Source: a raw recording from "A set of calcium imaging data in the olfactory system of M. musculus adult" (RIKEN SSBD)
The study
Two-photon calcium imaging in living adult mice at several levels of the olfactory system, comparing activity during nasal airflow (natural breathing, artificial sniffing or continuous flow) and during odors at several dilutions.

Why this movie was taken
It is one odor trial of many, not chosen for what it shows, so it may be uneventful. The mouse is tracheotomized, with artificial sniffing, one cycle per 0.6 s (inferred). GCaMP3 (brighter when calcium rises) is in mitral/tufted cells of the olfactory bulb; that these are dendrites in glomeruli is inferred. Odor: guaiacol 1:1000 (inferred from the file label), for 12 s. Stimulus times were not recorded; onset near 55 s, so end near 67 s, is only an estimate from sampled trials of this series. Both panels show the same 187 x 32 µm strip, 0.66 µm per pixel. Top: fluorescence in gray, fixed contrast, lightly smoothed. Bottom: dF/F against the 48-53 s mean, blurred by 4 µm: black no change, red +30%, yellow +80%, white +150% or more, blue -25%, cyan -50%. Detector offset is not subtracted; motion and bleaching are uncorrected. The 278 frames, 0.101 s apart, each average 3 scans and cover 48.0-75.9 s of an 81 s recording. No individual structure is labelled.

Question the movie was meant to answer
Does fluorescence in this strip change around the odor exposure or with the sniff cycle, and if so when, where and in which direction?

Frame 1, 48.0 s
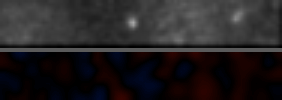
Mitral and tufted cells, the output neurons of the olfactory bulb, are at rest here before the estimated odor onset, with no part of the strip standing clearly above its own baseline. Each of these cells normally sends one apical dendrite into a single glomerulus, where its tuft receives glutamate from sensory axons that all carry the same odorant receptor, while periglomerular and short-axon cells shape and restrain that input. Calcium entering the excited tufts brightens GCaMP3. In other work, airflow alone can pace these cells, because many sensory neurons also respond to mechanical pressure; here a pump draws air every 0.6 s, and guaiacol will be added to that stream to test which tufts respond, and whether they rise or fall.

The diffuse GCaMP3 signal forms two broad, finely textured territories separated by a dimmer zone, probably neuropil of two neighboring glomeruli with a sparser gap between them. Two compact bright spots, one in the dim zone and one farther along, could be thick dendrites cut in cross-section or small, strongly labelled processes. The dF/F map holds only weak, patchy rises and dips, about what photon noise would give, and since this frame belongs to the reference period, values near zero are expected. One frame cannot reveal sniff coupling.

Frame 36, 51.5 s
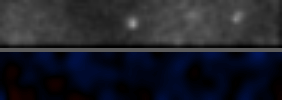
The mitral and tufted cells rest before the estimated odor onset, but their calcium already follows the sniff. GCaMP3 rises and falls once per 0.6 s pump cycle, by about ±3% in the second putative glomerulus and ±1.5% in the first, far below an odor-like surge but in every cycle. Air drawn over the sensory neurons is the likely driver, since in other work respiration-locked bulb activity arises mainly from their sensitivity to air pressure (PMC8007577).

The rhythm also appears, more weakly, in the dim zone and beyond the far border, so scattered light, blood flow or slight axial movement could supply part of it. Sideways movement explains little: the compact process shifts by less than 0.1 µm at this rhythm. The first glomerulus peaks some 0.08 s after the second, which a purely shared artifact would not give and which suggests different timing of airflow input.

Beneath the rhythm, the average over each sniff slips from about 1-2% above the reference near 48.8 s to 1-2% below by 50.3 s, in both territories together. A small fall in spontaneous input, a slight focus shift or bleaching could do this; no tuft switches on.

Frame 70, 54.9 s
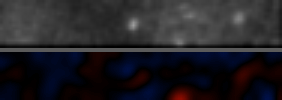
The mitral and tufted cells still show only their resting sniff rhythm as the estimated odor onset nears. GCaMP3 keeps swinging by about ±3% in the second putative glomerulus and ±1.3% in the first, with the first again peaking slightly later, so airflow probably keeps pacing their tufts.

Averaged over each sniff, fluorescence in both territories and the dim zone stays 1-2% low until about 52.3 s, rises to 1-2% above the reference by 53.3-53.8 s, and returns to it by 54.4 s. This shared rebound argues against bleaching as the main cause of the earlier dip; fluctuating input or slow focus changes fit better.

At 54.9 s the two compact processes move together by about 1 µm, and the one in the dim zone leaves a paired rise and fall in dF/F, the mark of tissue displacement. A small spot at the edge of the second territory, faintly visible before, brightens at the same moment by no more than about 18%. It could be a process entering focus or an early local calcium rise; persistence after the tissue settles would favor calcium.

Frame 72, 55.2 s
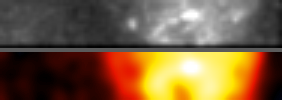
The mitral and tufted cells of one putative glomerulus are now strongly excited. Within about 0.2 s, GCaMP3 in the second territory climbs from baseline to roughly +30-80%, then to about +80-120%, passing +150% at one bright spot, while the first territory stays within a few percent of its reference. The compact process is still displaced by about 1 µm as the climb begins and returns toward its place while the signal grows, so movement cannot explain the surge.

Guaiacol arriving with a sniff is the likely cause. The surge starts near 55.0 s, about 0.24 s after the last peak of the resting sniff rhythm; three other guaiacol trials, with onsets from 55.3 to 55.8 s, start 0.24-0.26 s after theirs. Inhalation thus appears to gate the response, unless the odor valve was itself tied to the pump. Sensory axons sharing a guaiacol-sensitive receptor would release glutamate onto these tufts together, which fits the near-simultaneous rise and steep far border. Branching strands now stand out, probably dendrites filling with calcium. The dim zone's rise of about 30% could be peripheral dendrites or scattered light; its compact process gains little, so it may belong to another cell.

The small spot seen at 54.9 s did not seed this response: its site now rises least within the territory, which favors displacement.

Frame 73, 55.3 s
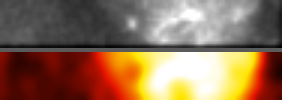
The mitral and tufted tufts of the responding glomerulus keep loading calcium. GCaMP3 in its core, +80-120% a tenth of a second ago, now largely reaches +150% or more, where the scale saturates and hides the peak. The whole climb has taken about 0.3 s, less than one sniff cycle, which fits continuing sensory glutamate release in a single inhalation plus the slow rise of GCaMP3. The same branching strands lead, and the patch that lagged has reached about +80%, so the tufts seem to rise together, by different amounts.

The dim zone rises to about +50-70%, its compact process still lagging. The +30% edge moves about 6 µm toward the first territory, but a fixed gradient growing brighter would do this without activity spreading.

The first territory also lifts, patchily, to roughly +10-20%. This could be weak recruitment of its own tufts, or out-of-focus light from its neighbor; a faint rise beyond the far border also allows a shared signal.

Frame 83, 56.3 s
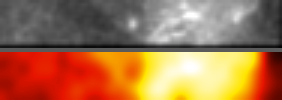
The first putative glomerulus is now probably recruited too, about a second after its neighbor. Its GCaMP3 signal stays near +10-16% until about 56.0 s, then climbs to nearly +30% across most of the territory by 56.3 s. Because the strong glomerulus is dimming then, its scattered light cannot explain this late rise, and the tissue beyond the far border, at about +15-20%, does not rise with it, arguing against a fully shared signal. Weaker or slower sensory drive would fit.

The strongly excited tufts no longer climb steadily but begin to pulse with the sniff. Averaged over the territory, GCaMP3 falls from about +142% to +129% at 55.6 s, recovers to +145% by 55.9 s, and falls to +120% at 56.2 s. The dips lie 0.6 s apart, one pump cycle, matching the weak rhythm these tufts showed before the odor, so each inhalation probably renews glutamate release and calcium drains between them. The true swings are larger, since the scale saturates at the peaks. Tissue movement is a poor explanation, because the compact process is most displaced, by about 1 µm, at 55.9-56.0 s and not at the dips; the altered strand pattern at 56.3 s still leaves room for a small focus change.

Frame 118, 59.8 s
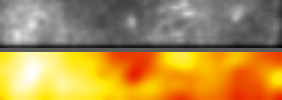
The two putative glomeruli have now exchanged dominance within the estimated odor period. The first territory's tufts climb from nearly +30% at 56.3 s to +60% by 56.9 s, and their average over each sniff reaches about +82% at 57.4 s and a plateau of +110-114% from 58.4 s, with the core near +130% and touching about +150% at sniff peaks. The second territory's sniff average falls from about +133% at 56.4 s to +84% at 59.8 s, so the first overtakes it near 58.3 s. Bleaching cannot explain opposite trends, and the strands stay in place.

Both glomeruli ride on the sniff. The second swings by about 40 points peak to trough, so its +50-70% at single moments is only the low point; the first swings by about 10 points, and its peaks come some 0.25 s before, or equally 0.35 s after, those of its neighbor. The two phases form separate domains meeting in the dim zone, so neither glomerulus's rhythm is just light scattered from the other. Sensory axons with different receptors probably deliver glutamate at different delays, and mitral and tufted cells vary in inhalation-linked latency in other work (PMC6597857).

The first glomerulus's neurons may also respond more slowly overall, while the early responders probably lose drive through receptor adaptation, less glutamate release or periglomerular inhibition; inhibition between glomeruli is untested. Tissue beyond the far border joins late, with one spot near +80% by 58.6 s, perhaps another glomerulus's edge.

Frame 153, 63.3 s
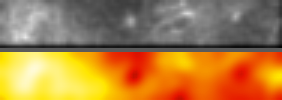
The mitral and tufted tufts of the first putative glomerulus hold a high plateau, still within the estimated odor period, and keep pulsing with each sniff. Averaged over the 0.6 s cycle, their GCaMP3 stays at +112-117% from 59.8 to 63.3 s, with the core near +130%, while each sniff swings the territory by about 15 points. Sensory drive thus probably balances calcium removal from one cycle to the next, with no clear sag yet.

The second glomerulus's tufts fade steadily, their sniff average sinking from about +84% to +67%. The sniff-locked swing shrinks less, staying near 35-40 points. The steady part of the response is therefore adapting more than the part renewed by each inhalation, as falling receptor drive, less glutamate release or sustained inhibition could produce. The first glomerulus now peaks about 0.2 s before, or 0.4 s after, its neighbor.

Bleaching could add to the decline, but the spot at the far edge holds at +76-80%. It and the tissue beyond the far border hardly pulse, so movement of the whole strip is not the source of the rhythm. Both compact processes form local dF/F minima although they remain bright; the dim zone's averages +42% falling to +33%. They probably belong to weakly responding cells, with light scattered from their neighbors diluted by strong resting fluorescence.

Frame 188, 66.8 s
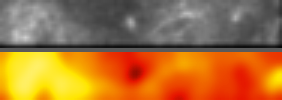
The mitral and tufted tufts of the first putative glomerulus slip off their plateau before the estimated odor end near 67 s. Averaged over each sniff, GCaMP3 stays near +110% until 64.9 s, then falls to about +101% by 66.4 s, while the core drops from about +130% to +115%. Removal of calcium now slightly outpaces entry, probably as sensory neurons adapt or periglomerular inhibition reduces glutamate release; an earlier odor end is possible, but so much remaining signal suggests continuing drive.

The second glomerulus's tufts weaken further, their sniff average falling from about +66% to +52%, yet each inhalation still lifts them by 30-35 points. Their dips and recoveries, about one every 0.6 s, are this sniff rhythm rather than separate bouts of activity or focus flicker, because they repeat with steady phase while the compact process moves by less than 0.1 µm at the pump rhythm. The first glomerulus swings by nearly 20 points, its peaks about 0.16 s before, or 0.44 s after, those of its neighbor, so the two populations keep sending output at different moments of the sniff.

The far-edge spot slips only slightly, from about +76% to +71%, arguing against uniform bleaching as the main cause. The dim zone's compact process sinks from about +32% to +26% on average, again consistent with scattered light from its fading neighbors.

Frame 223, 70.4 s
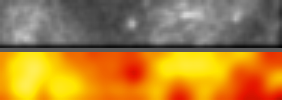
The mitral and tufted tufts of both putative glomeruli gain calcium again around the estimated odor end, one after the other. Averaged over each sniff, the first rebounds from about +99% at 66.8 s to +121% at 68.1 s, with its core near +140%, then falls to about +90% by 70.4 s. The second reaches its low of about +51% at 67.3 s and climbs more slowly to +65% by 69.7 s, largely holding there. Its jumps between about +40% and +85% are the sniff rhythm, about 40 points per cycle, on top of this smaller change.

The rebounds are not an accident of this trial: in three other guaiacol trials the first glomerulus turns upward 11.2-11.9 s after that trial's own odor onset, although onsets differ by 0.8 s. That interval fits the 12 s exposure and argues for odor removal as the trigger. An off-response could arise as receptors recover from adaptation or periglomerular inhibition lifts; a valve-related change in flow is also possible, though the 0.6 s rhythm does not change. Relief from inhibition by the fading first glomerulus remains a guess, and fits poorly with the second's rise starting while the first still climbs.

The far-edge spot barely changes, slipping from about +72% to +67%, so a shared artifact explains little. The first glomerulus still peaks about 0.14 s before, or 0.46 s after, its neighbor in each sniff.

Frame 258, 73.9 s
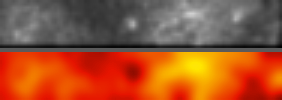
The mitral and tufted tufts of the first putative glomerulus are now clearing their calcium, while the second glomerulus loses its own more slowly, so dominance passes back to the second. Averaged over each sniff, GCaMP3 in the first falls from about +90% at 70.4 s to +68% by 71.6 s and +38% by 73.9 s, and the second, falling only from about +64% to +45%, overtakes it near 72.7 s. The indicator does not set this pace: within single sniffs the second glomerulus loses some 30 points in about 0.3 s. The long tail probably reflects continuing, weakening input, from lingering odor or slow receptor shutdown; glutamate signals onto these dendrites can outlast an odor in other work (PMC8059884).

Both keep pulsing with the pump, by about 35 points in the second and 17 in the first, so inhalation still drives them after the estimated odor end. The second glomerulus's core reaches +75-80% only at sniff peaks; its average sinks from about +78% to +56%, so this is a slowly weakening late response, not a held one.

The far-edge spot slips from about +67% to +53%, as fading odor drive would predict. The dim zone sinks to about +25% and its compact process to about +17%, consistent with less scattered light. Neither glomerulus has regained baseline.

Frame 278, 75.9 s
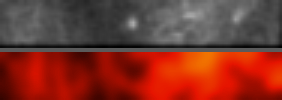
The mitral and tufted tufts keep clearing calcium while still pulsing with every sniff. Averaged over the 0.6 s cycle, the first putative glomerulus falls from about +38% to +29%, while the second has levelled off near +44%, with its core near +57%. Around those averages the second swings between about +27% and +60%, and the first between about +21% and +38%, so the low values at 75.9 s are partly a sniff trough rather than a final collapse.

The period is 0.60 s, that of the pump, with a steady phase. The first glomerulus peaks about 0.13 s before, or 0.47 s after, the second, so the two are offset by roughly a quarter cycle rather than strictly opposite. Tissue motion is an unlikely source: sideways movement at this rhythm is only about 0.1 µm, the far-edge spot barely pulses, and movement would not give two neighboring glomeruli fixed, different phases. The blurred strands at the low points are better read as dendrites losing calcium between inhalations, although a small axial shift cannot be excluded.

The far-edge spot slips from about +53% to +43%. All three sites remain above baseline, so the effect attributed to guaiacol outlasts the estimated odor end by several seconds, carried by input that inhalation still paces.

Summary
Mitral and tufted cells carry the olfactory bulb's output; their dendritic tufts receive glutamate from sensory axons within glomeruli, while local interneurons restrain that input. Entering calcium brightens GCaMP3. The strip probably spans two glomeruli, separated by a dimmer zone.

Before 55 s the tufts stayed near rest but already followed the 0.6 s sniff, by about ±3% in the second glomerulus and ±1.5% in the first. From 55.0 s the second glomerulus's tufts were strongly excited, their core passing +150% by 55.3 s. The first rose clearly about a second later, overtook the second near 58.3 s, and held a plateau of about +110-117% (sniff average) until 64.9 s, while the second sank to about +51% by 67.3 s.

Around the estimated odor end both rose again, the first to about +121% at 68.1 s and the second to +65% at 69.7 s. The first then cleared its calcium faster, crossing below the second near 72.7 s; by 75.5 s they averaged about +29% and +44%. Sensory drive, adaptation and inhibition probably shape these courses, but none was measured separately.

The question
Odor: yes, within the limits of the estimated timing. Fluorescence rises well above baseline in both putative glomeruli, the second from 55.0 s and the first mainly from about 56.1 s; a small site at the far edge nears +80% by 58.6 s. The signal remains elevated at 75.9 s, and there is no sustained fall below baseline. Three other guaiacol trials repeat this sequence. Without a stimulus record or odor-free control, guaiacol is the likely cause, not a proven one.

Sniff: yes. Both glomeruli pulse every 0.60 s before, during and after the estimated exposure. From 57 s the swing is about 32-40 points peak to trough in the second and 10-19 in the first. The two keep different phases, and sideways tissue movement at this rhythm is only about 0.1 µm. The weak pre-odor rhythm spans the whole strip, so blood flow, axial movement or scattered light may contribute to it. Airflow itself was not recorded, so the link to the pump rests on the matching period.

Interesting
1. The two glomeruli pulse at different moments of the sniff. Before the odor the first peaks about 0.08 s after the second; during it, 0.35-0.44 s after (equally 0.16-0.25 s before), and the other trials show similar offsets. Odor thus shifts the relative timing of two output channels, which could help code it. Confidence in the offset is high, in its cause low. Recording airflow, imaging sensory-axon release and comparing odors would test it.

2. Dominance passes from the second glomerulus to the first near 58.3 s and back near 72.7 s; in all four trials the first exchange comes 3.1-3.3 s after onset. Receptor kinetics, adaptation or inhibition between glomeruli could do this; in other work glutamate input itself can adapt, build slowly or outlast the odor (PMC8059884). The sequence is secure, the cause is not. Blocking GABA receptors while imaging glutamate would separate these.

3. Both glomeruli rebound near the estimated odor end. The first turns upward 11.2-11.9 s after onset in all four trials although onsets differ by 0.8 s, which fits the end of a 12 s exposure. An off-response, lifted inhibition or a valve-related flow change could explain it. Varying odor duration and running blank-valve trials would test this.

4. The compact process in the dim zone stays bright but gains least in dF/F, and its brightness above its surroundings never rises more than slightly. It probably belongs to a weakly responding cell, with surrounding or scattered light supplying most of its apparent rise. Tracing it in a z-stack and subtracting surrounding signal would help.

